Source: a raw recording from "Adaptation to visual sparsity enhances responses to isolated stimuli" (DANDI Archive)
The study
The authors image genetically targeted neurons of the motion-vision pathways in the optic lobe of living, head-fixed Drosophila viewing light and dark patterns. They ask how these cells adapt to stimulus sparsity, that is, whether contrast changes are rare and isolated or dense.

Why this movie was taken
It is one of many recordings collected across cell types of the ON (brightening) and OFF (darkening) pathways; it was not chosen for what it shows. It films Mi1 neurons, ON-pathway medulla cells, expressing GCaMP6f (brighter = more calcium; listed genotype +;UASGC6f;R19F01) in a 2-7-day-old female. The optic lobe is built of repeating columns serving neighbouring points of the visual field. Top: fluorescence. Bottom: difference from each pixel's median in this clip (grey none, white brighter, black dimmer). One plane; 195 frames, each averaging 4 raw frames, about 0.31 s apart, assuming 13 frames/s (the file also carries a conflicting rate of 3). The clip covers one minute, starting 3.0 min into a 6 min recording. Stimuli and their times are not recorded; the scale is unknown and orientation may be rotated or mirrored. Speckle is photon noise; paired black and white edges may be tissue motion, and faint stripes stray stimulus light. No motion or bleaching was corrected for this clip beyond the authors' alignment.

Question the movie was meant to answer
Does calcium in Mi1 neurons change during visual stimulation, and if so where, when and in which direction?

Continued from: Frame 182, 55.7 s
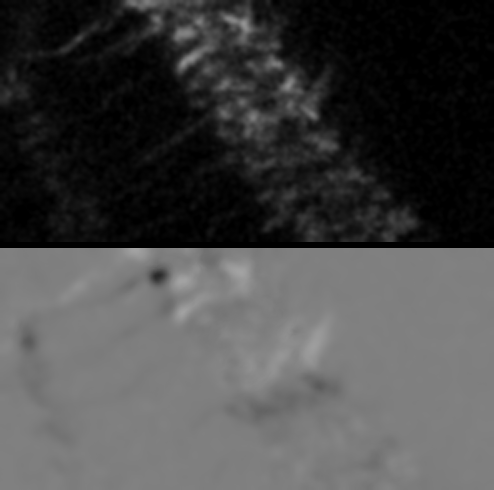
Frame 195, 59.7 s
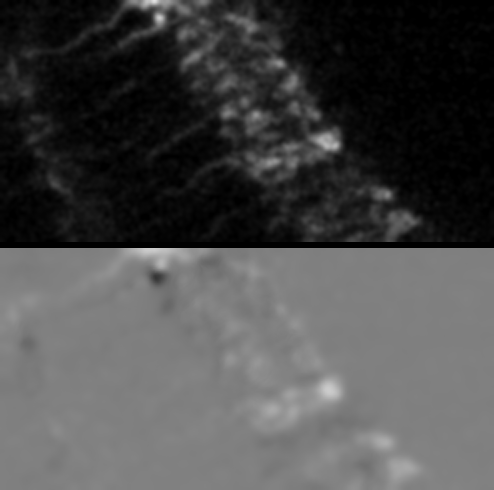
Mi1 columns pass through a low-calcium trough and reactivate, with the lower-middle column swinging furthest. The lowest columns rise briefly at 56.3 s, then nearly the whole band dims by 56.9 s. Upper and mid-band columns return to about median by 57.8 s while the lower-middle column stays at about half its own. That column's outer arbor crosses above median by 58.2 s and its inner arbor by 59.4 s; both are raised by about a third to two-thirds at 59.7 s, beside dim tissue below. The lowest outer arbors double.

Light probably reaches the lower-middle point later, lifting L1 inhibition there, and rebound could add. Focus probably deepened the trough, but cannot explain so local a reversal.

The column's axon becomes distinct by 59.7 s, while lower M9-10 terminals only return to about median, again suggesting a smaller output increase.

At the upper edge, arbors and one axon surge, and the part of the M9-10 patch that this axon reaches rises above median. Two swellings lie side by side here, both visible from the start. The upper one brightens with the edge arbors, while the lower one and its own part of the patch stay low. These are therefore probably two neighbouring neurons. The lower neuron's long joint deficit could be silence or a local loss from the plane; the movie does not decide.

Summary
Mi1 neurons relay brightening through the medulla. In other work, light relieves L1's glutamatergic inhibition, with GABA receptors contributing (PMC6845231), so Mi1 depolarises, calcium enters, and acetylcholine reaches T4 in M10. Here, outer and inner arbors of a column rose and fell together, while neighbouring columns often followed different schedules.

For the first 25 s, calcium was often high in the upper and middle columns, with surges near 4.3-4.9, 10.5, 15.7, 17.8 and 24.3 s. Activity shifted to lower columns near 11.4-12.0 s, and recruitment was broad by 21.5 s. From 26.2 s the upper columns stayed mostly low, interrupted near 38.5-39.7 s, while the lower-middle column was raised at 32.0-33.5 s and pulsed at 34.5-35.4, 38.5 and 43.4 s. Upper columns rose at 52.9 s, upper and middle columns surged at 54.8 s, and the lower-middle column rose at 59.7 s.

Axons often followed their own arbors almost in proportion, and probable M9-10 terminals more weakly. The set of visible axons changed near 26, 46 and 55-58 s, so plane shifts probably exaggerated several shared falls and confound slow changes.

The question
Partly. Mi1 calcium clearly changes in both directions, in column-sized groups of M1-M5 arbors, their axons and, more weakly, terminals. The best evidence is local: upper-middle columns rising at 4.0-4.3 s, opposite changes across a border at 14.8-15.1 s with axons following their own columns, the lower-middle column and the one below it surging beside quiet upper columns at 34.5-35.4 s, and the lower-middle rise at 59.7 s. Whole-field drift or bleaching cannot readily produce these.

The movie does not show that stimuli caused the changes, because stimulus times are absent. In recordings of Mi1 from three other flies, each showing the first minute, calcium peaked at nearly the same clip times about every six seconds, so Mi1 in this preparation very probably follows the display. This clip, from later in its recording, lacks that regular pattern, consistent with a different stimulus but not proof of one. ON drive and L1 inhibition remain inferences, and adaptation to sparsity cannot be assessed. The conflicting frame rate also makes the durations, and their match to GCaMP6f decay, provisional.

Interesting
1. Terminal changes looked small beside arbor pulses, partly because terminals are dim. In proportion, the lower-middle axon changed about 0.9 times as much as its arbors, but pooled terminals only about 0.4 times. One traceable neuron's terminal patch changed about as much as its swelling, so pooling inactive columns may explain much of the gap; different calcium entry or buffering could explain the rest. Confidence in a true compartment difference is low. Volumetric imaging with a red structural marker, plus acetylcholine imaging at T4, would test it.

2. The lower-middle column often opposed the columns above it (14.8-15.1, 34.5-35.4 s). The contrast is convincing; its cause is not. It could be independent luminance or lateral inhibition sharpening the border. Single-column flashes with and without surround light, then silencing candidate inhibitory inputs, would separate these.

3. Upper columns shifted from mostly high to mostly low calcium at about 26 s, with fast fluctuations on top, while the lower-middle column still pulsed. This could reflect local luminance history, adaptation or behavioural state. Confidence in a physiological shift is low, because the visible axon pattern changed at the same time. Repeating identical stimuli while tracking walking and correcting motion volumetrically would test it.

